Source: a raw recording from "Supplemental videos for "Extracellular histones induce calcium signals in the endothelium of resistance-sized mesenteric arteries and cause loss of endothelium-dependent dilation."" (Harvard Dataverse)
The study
The authors examine how extracellular histones act on the endothelium of small mesenteric arteries, imaging intracellular Ca2+ in live vessels opened flat (en face). The other four videos are from Cx40-GCaMP-GR mice given histones or the TRPV4 agonist GSK1016790A, with or without prior store depletion by cyclopiazonic acid.

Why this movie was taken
It is the only human recording in the set, a mesenteric artery from a human donor loaded with the Ca2+ dye Fluo-4 (green pseudocolour, brighter when Ca2+ rises). Histones (10 µg/ml) were added at 60 s, about frame 85, according to the authors' legend; the source video shows its histone label from the first frame, so this time rests on the legend alone. There are 167 frames, about 0.72 s apart, from 0 to about 120 s. Scale unknown. Each source frame averages 10 consecutive 30 ms exposures, and pairs were averaged again here, so very brief events may be blurred. The video is compressed, contrast-adjusted, cropped and shrunk; brightness cannot be compared between movies. It is an author-chosen example, and no untreated control was deposited.

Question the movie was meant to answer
Does endothelial Ca2+ in a human artery change after histones are added, and if so when, in which cells and in what pattern?

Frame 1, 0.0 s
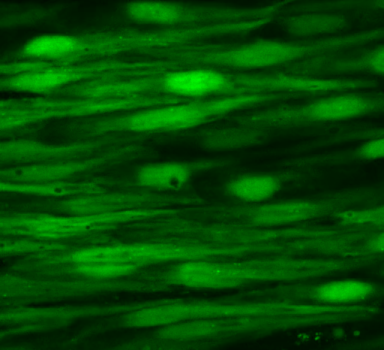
The endothelium of this human mesenteric artery is a single sheet of flat, spindle-shaped cells lying parallel, an alignment that in other arteries follows the direction of blood flow. These cells normally keep cytosolic Ca2+ near 100 nM by pumping it out and into the endoplasmic reticulum. They raise it by opening plasma-membrane channels such as TRPV4 or by IP3-driven release from the store, and in small arteries such rises activate K+ channels and nitric oxide synthase, relaxing the muscle beneath. Histones, spilled into blood by dying cells and neutrophil traps, are strongly basic and bind or perturb membranes. The experiment asks whether they let Ca2+ in, and whether cells respond together or individually.

By the legend, histones arrive only at 60 s, so this should be the resting sheet. Fluo-4 fills the cells and glows most over the oval nuclei, probably because the cell is thickest there and the dye is brighter in nucleoplasm; these ovals should not be read as Ca2+ hot spots. Brightness differs between neighbours, but single-wavelength Fluo-4 also varies with dye loading and thickness, so one frame cannot rank their Ca2+. Small bright specks are probably dye trapped in organelles. Activity can be judged only from change within each cell.

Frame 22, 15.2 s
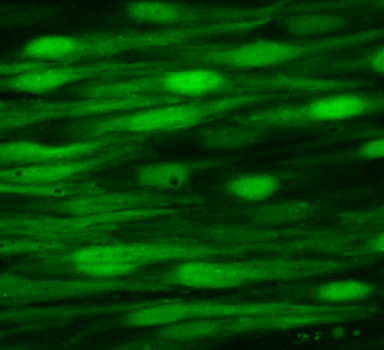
Individual cells are already changing their Ca2+ about 45 s before the legend's histone time, so this resting sheet is not silent. A few cells load their cytosol while others clear it. Two adjacent spindle cells at the left edge brighten progressively from about 7 s to 15 s, and a separate cell toward the right brightens over its nucleus and cytoplasm mostly between 10 and 15 s. Meanwhile the cell with the dim, elongated nucleus right of centre loses much of its signal within the first 5 s and stays low, as if ending an earlier rise. These opposite changes in fixed outlines argue against focus drift or bleaching as the sole cause.

The slow, cell-wide rises probably reflect IP3-driven store release, perhaps with some influx, and the falls pumping by SERCA and PMCA; neither is tested here. No wave crosses the sheet, although the paired cells might be coupled. Any histone effect must therefore exceed this asynchronous baseline.

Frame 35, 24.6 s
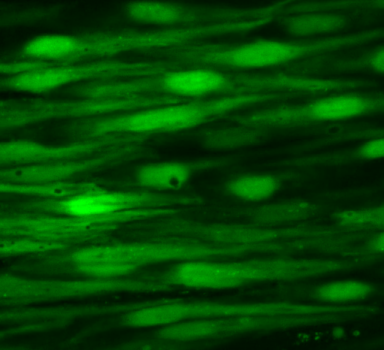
One resting cell, just below the left-edge pair, now fires an abrupt Ca2+ transient, still well before the legend's histone time. Its Fluo-4 signal stays low through 22.4 s, jumps over the nuclear region by 23.1 s, and by 24.6 s is stronger and extends farther along the cell body. A rise within about 1.5 s after a flat baseline suggests a threshold process, probably IP3 receptors recruiting one another through Ca2+-induced release, though a burst of influx could also trigger it; in rat mesenteric endothelium, spontaneous release persists without external Ca2+ and is attributed to IP3 receptors [PMC6891240]. Ca2+ entering through nuclear pores could explain the bright nucleus, along with cell thickness.

No touching cell fires as strongly, but the strands just beneath load by roughly a quarter to a third between 21.7 and 24.6 s, starting by 22.4 s, no later than the jump itself. That would suit weak gap-junction coupling or a shared trigger. Meanwhile the left-edge pair dims after about 17-20 s, consistent with slower pumping by SERCA and PMCA. The cell with the pitted nucleus brightens by about a third near 18-20 s, and another near the right edge brightens late. Spontaneous baseline activity therefore includes sharp transients as well as slow drifts.

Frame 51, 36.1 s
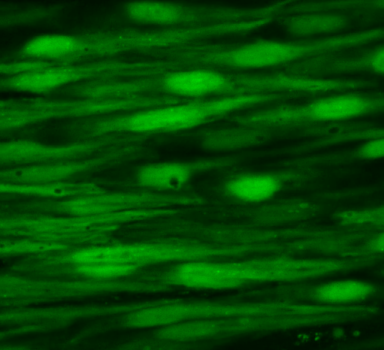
The cell that fired now clears its Ca2+, showing that a baseline transient can end without recruiting the sheet. Its signal remains high at 26.7 s, falls steeply by 30.4 s, and is near its pre-firing level by 34-36 s. Removal therefore takes several times longer than the roughly 1.5 s rise, as expected if a brief opening of IP3 receptors or influx channels stops and SERCA and PMCA pump the load away. The return of signal also argues against a membrane tear, which would tend to let Ca2+ stay high or dye escape.

The strands just beneath it follow a course of their own. They peak about 40% above rest at 27.5 s, when the firing cell is already falling, clear by 30-31 s, and load again by 32.5 s. That separate timing rules out glare and suggests weak local coupling or independent release, although no strand fires as strongly. Elsewhere, the cell with the compact nucleus right of centre loads in two steps, near 30 s and again by 36.1 s, with partial clearing between; the overlapping cells at lower left brighten modestly, while the large-nucleus cell at upper right of centre dims slightly. These separate courses, still before the legend's histone addition, fit largely asynchronous signalling by individual cells.

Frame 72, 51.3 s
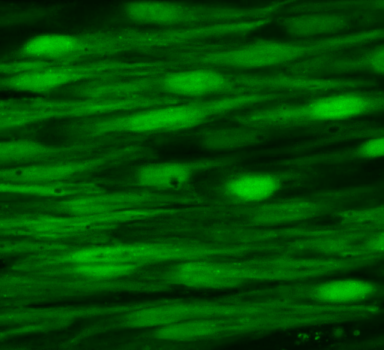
The cell with the compact nucleus, which had been loading in steps, now fires a Ca2+ transient on top of that raised level, still before the legend's histone time. Its Fluo-4 signal is nearly steady to 41.2 s, jumps by 41.9 s, stays high to about 46 s and is back at its raised starting level by 51 s. A plausible reading is that the earlier load primed IP3 receptors, which Ca2+ itself sensitises, until they released together; pumps then cleared the burst. A pulse of influx could look the same. The signal is strongest over the nucleus, where the cell is thickest, so the frames cannot locate the source.

The dim cell just below and to the right does not simply lag. It begins brightening after 36 s alongside the compact-nucleus cell's own loading, peaks with it near 46 s, dips, and rises again by 51.3 s. It shows no step when its neighbour jumps, so the rise is not scattered light; weak coupling or a shared drive would fit. The pitted-nucleus cell on the other side brightens briefly by about 12% at 44 s and clears by 48 s, too little to call propagation. The large-nucleus cell at upper right of centre clears from about 44 s, and a lower-centre cell dims too, so the wider sheet remains asynchronous.

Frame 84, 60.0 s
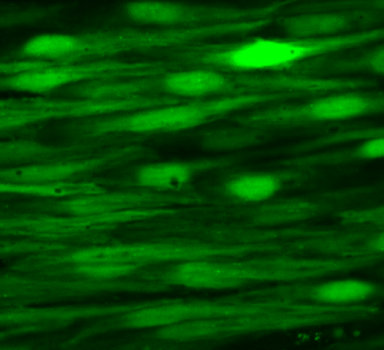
The large-nucleus cell at upper right of centre, which had cleared Ca2+ until about 53 s, fires the strongest transient so far, right at the legend's histone time. Its Fluo-4 signal creeps up by about 15% from 53 to 58 s, lifts at 58.6 s mainly at one end of the nuclear region, jumps by 59.3 s, and by 60.0 s floods the cell body and its tapering ends, bright enough to clip, so the peak cannot be sized. A local start followed by cell-wide filling fits a trigger site recruiting IP3 receptors through Ca2+-induced release, though local influx could start it too. The slow foot before the jump is compatible with Ca2+ priming those receptors, although it starts from this cell's lowest level so far.

The onset slightly precedes 60 s. The cell bordering it at upper right begins brightening within about 1 s and is up by roughly a quarter at 60.0 s, so a neighbour is already joining; most other cells stay nearly flat. With spontaneous firing already seen, histone causation cannot be claimed unless the delivery time is loose or more cells follow. The compact-nucleus cell also rises again modestly near 54 s, then declines, suggesting repeated release or influx.

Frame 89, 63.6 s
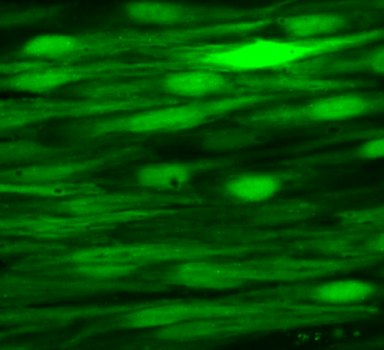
The firing cell keeps its Ca2+ high instead of clearing it, and a local group around it has joined in. In the firing cell the signal keeps extending into the tapering left end through 63.6 s. This fits regenerative release or continuing influx along the cell, although clipping over the body could make a cell-wide climb look like spread. It has not yet outlasted the earlier transients clearly, so a sustained response is unproven.

The bordering cell at upper right, already lifting at 60.0 s, doubles its signal by 62.9 s and then levels off. A dim cell just below the firing cell gains more than half by 63 s, and the tip of a thin strand on its upper flank climbs from about 60.7 s. Half-rises fall about 2, 2.5 and 3.5 s after the firing cell's jump. That ordered lag would suit Ca2+ or IP3 passing through gap junctions, or released ATP, but histones acting on each cell separately could look similar. The nuclear outlines and the plateau in the bordering cell argue against mere glare. A cell near the bottom of the field also brightens briefly by about a fifth at 62 s, too distant to be contact spread. Most other cells remain nearly flat, so the response is local.

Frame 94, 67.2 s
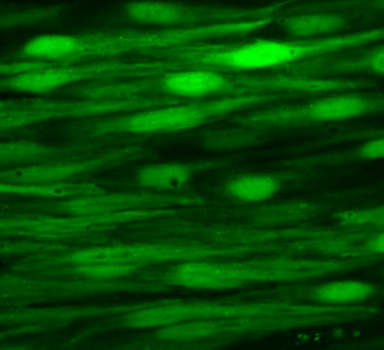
The strongest firing cell is now clearing its Ca2+, so its response looks like a long transient rather than the sustained load the last note left open. Its Fluo-4 signal recedes from the thin tapering ends from about 65 s and then the body dims enough by 67.2 s for nuclear texture to reappear. Thin ends have more membrane per volume, so PMCA and SERCA may empty them faster, though they would also drop out of clipping first. The bordering cells at upper right and below fall as well, so their rises were brief.

A weak Ca2+ rise meanwhile runs away from this group along the thin strand toward the upper-left cell. Its half-rise passes the near tip at about 62.3 s, the middle at 63.3 s and the far part at 64.5 s, shrinking from more than half to about a quarter above rest, and the upper-left cell then gains nearly a tenth. A shrinking, slowing signal suits diffusion of IP3 or Ca2+ through coupled cells without full regeneration. The oval-nucleus cell below and to the left also brightens by about a fifth, mostly from 63.6 to 65.8 s. That delay would suit slow coupling, but the same cell reached this level on its own near 17 s, so the rise need not be a response. No sheet-wide response has appeared about 7 s after the legend's addition time.

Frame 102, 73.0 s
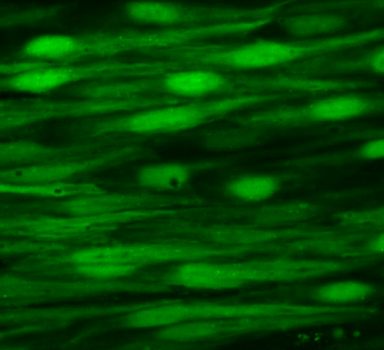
The strongest firing cell now completes most of its Ca2+ removal. Its Fluo-4 signal falls steeply between 67.2 and 69.4 s, then creeps down to 73.0 s. A fast fall with a slower tail would suit release or influx shutting off while SERCA and PMCA remove the bulk, then slowing as Ca2+ nears resting level; unclipping exaggerates the contrast little, since the body was already below full saturation by 68 s. The whole event lasts roughly 11 s, close to the first baseline transient, so its duration does not mark it as histone-driven, though it is brighter.

The bordering cell at upper right keeps fading, and the oval-nucleus cell dims slightly by 73.0 s. Meanwhile a cell near the left edge, below the bright upper-left one, brightens over its nucleus mainly between 70.8 and 73.0 s. It lies several cell widths away, but the weak rise that crossed the strand between them reached the upper-left cell a few seconds earlier, and the far part of the strand is still raised as the near part fades. Coupled spread is therefore possible, though independent firing is too, since the signal was small where it arrived. Activity remains confined to a few cells 13 s after the stated addition.

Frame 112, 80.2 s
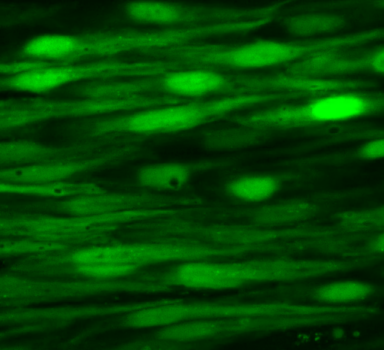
A new cell, the oval-nucleus cell toward the right edge, fires an abrupt Ca2+ transient about 18 s after the stated histone addition. Its Fluo-4 signal stays flat to 76.6 s, lifts at 78.1 s, jumps by 78.8 s and clips over the nuclear region by 79.5-80.2 s, while its long leftward arm brightens by about half. The sharp rise from a flat baseline again fits regenerative IP3-receptor release, or a burst of influx. Thickness and dye behaviour over the nucleus can explain the contrast with the arm, so the source stays unlocated.

The large-nucleus cell had largely recovered before this, and most intervening cells stayed quiet, so a wave arriving from it is unlikely. Spread away from the new firing cell is another matter: a dim cell lying between the two jumps by about 60% in the last frame step, some 1.5 s after its neighbour. A rise that abrupt looks like firing in its own right, perhaps ignited by Ca2+, IP3 or ATP from next door. The left-edge cell that rose earlier peaks at 76.6-78.1 s and then dims slightly.

The two brightest events fall at or after 60 s, which could mean histones strengthen firing, but dye loading differs between cells and two events are too few.

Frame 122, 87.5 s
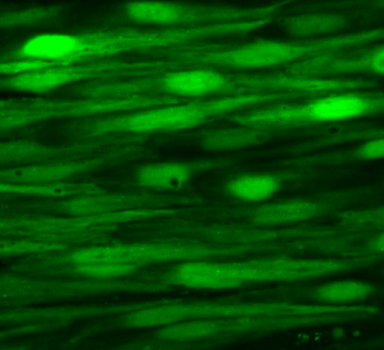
The cells around the right-hand cell now rise one after another, and the bright upper-left cell fires separately, the third very strong Ca2+ transient at or after 60 s. The dim cell bordering the right-hand cell peaks at 81.7 s, about double its rest. The rounded profile at the right edge peaks near 83 s, about 40% up, and the dim cell on the other side climbs by half to about 87 s. Half-rises follow the right-hand cell's by about 2, 3 and 4 s. This graded order suits local spread of IP3, Ca2+ or ATP, weakening as it goes, and the delays rule out glare; histones acting on each cell in turn remain possible. The elongated dim cell farther below also brightens by about half, by 87.5 s, but it did as much before 60 s.

In the upper-left cell Fluo-4 barely changes through 81.0 s, jumps by 82.4 s, clips over the nucleus and is still high at 87.5 s. The abrupt onset again suits regenerative IP3-receptor release or an influx burst. Strands just beneath brighten by about 85 s, perhaps through gap-junction spread, though they may be this cell's own extensions. The nucleated neighbour below does not fire again.

The right-hand cell begins clearing over its nucleus while its arm stays raised. More strong firing now follows 60 s, which favours a histone effect, but it is uncontrolled.

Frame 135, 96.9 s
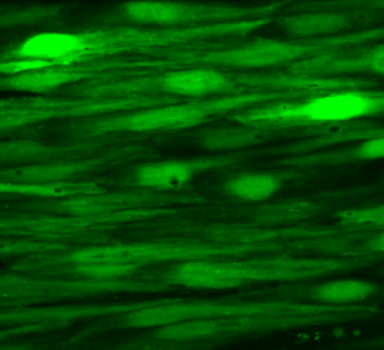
Two cells that fired after 60 s now fire again before their Ca2+ has fully cleared, so the response looks repetitive rather than one-off. In the right-hand cell, Fluo-4 falls until about 90 s, creeps up from 92.5 s, then jumps by 96.9 s, flooding the nucleus and, more strongly than before, the long arm. The slow foot before the jump suits Ca2+ sensitising IP3 receptors until they release together, with stores partly refilled in between; pulsed influx could do the same.

The upper-left cell dims partly by 92-94 s and climbs again by 95.4 s. The strands beneath dim and brighten with it, which favours its own extensions, though tight coupling remains possible. The two cells lie far apart with quiet cells between, and their repeat intervals differ (about 13 and 18 s), so independent oscillators are likelier than a wave.

A right-edge cell rises by 92.5 s, while the compact-nucleus cell fades. Repetitive strong firing fits a histone effect, but in few cells, and the compact-nucleus cell also rose twice before 60 s.

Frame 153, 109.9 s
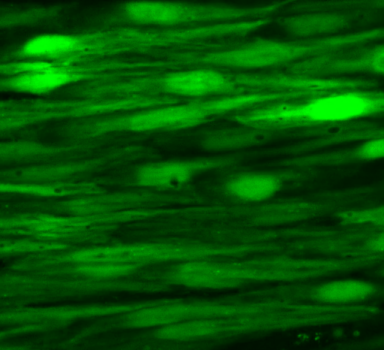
The nucleated cell below the bright upper-left cell now fires strongly for the first time, about 50 s after the stated histone addition. Its Fluo-4 signal rises modestly by 100-103 s, falls back close to its earlier level by 107-108 s, then jumps almost entirely between 109.2 and 109.9 s. Because that partial load had mostly cleared before the jump, and a larger one near 77 s did not ignite it, simple priming of its IP3 receptors by Ca2+ is not enough; a fresh trigger such as new IP3 or an influx burst is likelier. The upper neighbour has been clearing since about 99 s, so this is no immediate spread; slow gap-junction passage of IP3 is possible, as is independent firing. Strands between them begin brightening with the lower cell, so the earlier reading that they all belong to the upper cell is weakened.

The right-hand cell holds its nuclear signal at clipping for about 13 s, longer than its first peak, so influx may continue or release repeat faster than pumps clear it; clipping hides any oscillation. Its unclipped arm peaks near 103 s and then slowly falls, so the load is already easing there. The pitted-nucleus cell dims, then partly recovers, and lower-left strands brighten modestly. More cells are active, but still not in synchrony.

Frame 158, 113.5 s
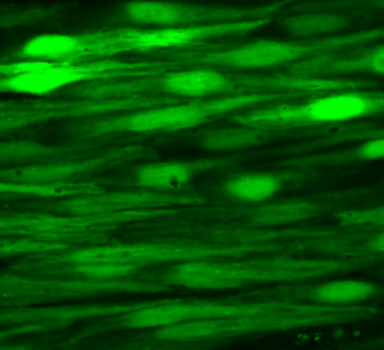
A strand of thin cytoplasm to the right of the upper-left nucleus now starts a Ca2+ rise of its own. It is quiet through 112.0 s, lights up over a short stretch at 112.8 s, and by 113.5 s is brighter there and raised along the strand in both directions. This is the clearest local start so far, away from any nucleus, so nuclear thickness cannot explain it. It fits clustered IP3 receptors igniting and recruiting others, though local influx through channels such as TRPV4 could also begin it. Whether the strand belongs to the upper-left cell or an overlapping neighbour is unclear.

The lower left-edge cell keeps loading, reaching clipping over its nucleus by about 111-112 s and brightening along its rightward extension. The right-hand cell's arm fades while its nuclear region stays near clipping, so its long plateau is starting to end. Most other cells change little, so strong activity remains confined to a few cells.

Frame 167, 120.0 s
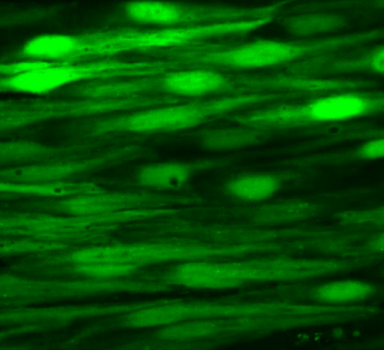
The Ca2+ rise that ignited in the strand beside the upper-left nucleus now travels both ways along it. The starting stretch is brightest at 114-115 s, then slowly dims, while signal climbs in the part nearer the upper-left nucleus and runs out to the tapering right tip by about 115.7-116.4 s, where it stays to 120.0 s. That suits a regenerative wave of IP3-receptor release with pumps clearing behind it, although diffusion from a local influx site could contribute; the right end rises less, so the wave weakens as it goes.

Cells bordering the strand then load in order of their distance from the ignition point. The top-edge cell, closest, reaches half of its rise at 114.7 s and is about 40% up by 117 s; the oval-nucleus cell follows at 115.2 s with a small gain; and the large-nucleus cell near the far tip follows at 115.7 s, also about 40% up by 118.6 s. This sequence favours local coupling through gap junctions or released ATP, but independent firing remains possible: a thin strand in the lower half flashes briefly at 115.7 s, far from this group. The two upper-left nucleated cells stay clipped over their nuclei, the right-hand cell's arm keeps fading, and the pitted-nucleus cell dims.

By the end, strong, often repeated or prolonged Ca2+ rises have followed the stated addition, in single cells and small neighbouring groups. This fits a histone effect, but baseline firing and the missing control leave causation unproven.

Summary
The endothelial sheet holds cytosolic Ca2+ low with pumps and raises it by store release or influx; in small arteries such rises generally promote relaxation. Here the cells signalled individually even at rest. Slow loading and clearing began within 15 s, an abrupt transient near 23 s cleared by about 34 s while strands beneath it rose more weakly, and the compact-nucleus cell fired at 42-46 s. The large-nucleus cell began firing strongly at 58.6 s, around the stated histone addition, and largely cleared by 73 s. By 96.9 s its Fluo-4 signal is back within its pre-firing range, which argues against lasting membrane rupture in that cell.

Strong firing followed in the right-hand cell (78 s, again by 97 s), the upper-left cell (82 s, again by 95 s) and its lower neighbour (109 s). Near 113 s a rise started in a cytoplasmic strand and travelled along it. Neighbours joined within about 2-4 s around the large-nucleus cell (60-63 s), the right-hand cell (80-83 s) and the strand (114-116 s). Regenerative IP3-receptor release is plausible throughout, but influx was not excluded: histone-induced Ca2+ events elsewhere, in mouse arteries and cultured cells, need extracellular Ca2+ [PMC12338662].

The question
The movie answers partly. After 60 s, endothelial Ca2+ shows stronger rises than before, some repeated or prolonged, in a minority of cells. The clearest responders are the large-nucleus cell (67.2 s), the right-hand and upper-left cells (96.9 s), and the upper-left cell with its lower neighbour and adjoining strand (120.0 s). Onsets of strong firing are staggered over about 50 s, with short-range recruitment around three sites but no sheet-wide wave; the lower half shows only weaker or brief changes.

Causation is not shown. Cells fired before 60 s, the first strong event slightly precedes the stated addition, delivery is not visible, no untreated control exists, and clipping hides peak size. In other preparations given a higher dose, histones took about 2-5 min to produce Ca2+ surges [PMC12338662], so firing at the very moment of addition is hard to credit to them.

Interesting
1. The rise near 113 s begins in thin cytoplasm away from a nucleus. It could mark an IP3-receptor cluster or a TRPV4 influx site, perhaps near a contact with muscle, where TRPV4 events concentrate in small arteries under muscarinic stimulation [PMC3765507]. The local start is fairly certain; its mechanism is not. Faster imaging with IP3-receptor block, TRPV4 block or Ca2+-free bath would separate them.

2. Strong responders after 60 s cluster in the upper half, whereas the sharp transients before it were in the lower half, whose cells did not fire strongly again. This could reflect differences in receptors, stores or coupling, uneven histone delivery, or chance. The pattern is clear, but one field is a small sample. Fluorescent histones and vehicle controls, with ratiometric Ca2+ imaging, would test this. Gap-junction block needs care, since carbenoxolone itself suppresses IP3-evoked release [PMC9328419].

3. Small, round, dye-poor spots stand out in or beside some bright cells, such as the large-nucleus cell at 67.2 s and the strand at 120.0 s. At least one beside the large-nucleus cell is faintly there before that cell fires, so brighter dye probably reveals such spots rather than histones creating them. They could be vacuoles, lipid droplets or overlying particles. Confidence is low. Membrane and lipid dyes with z-stacks, before and after histones, would distinguish these.

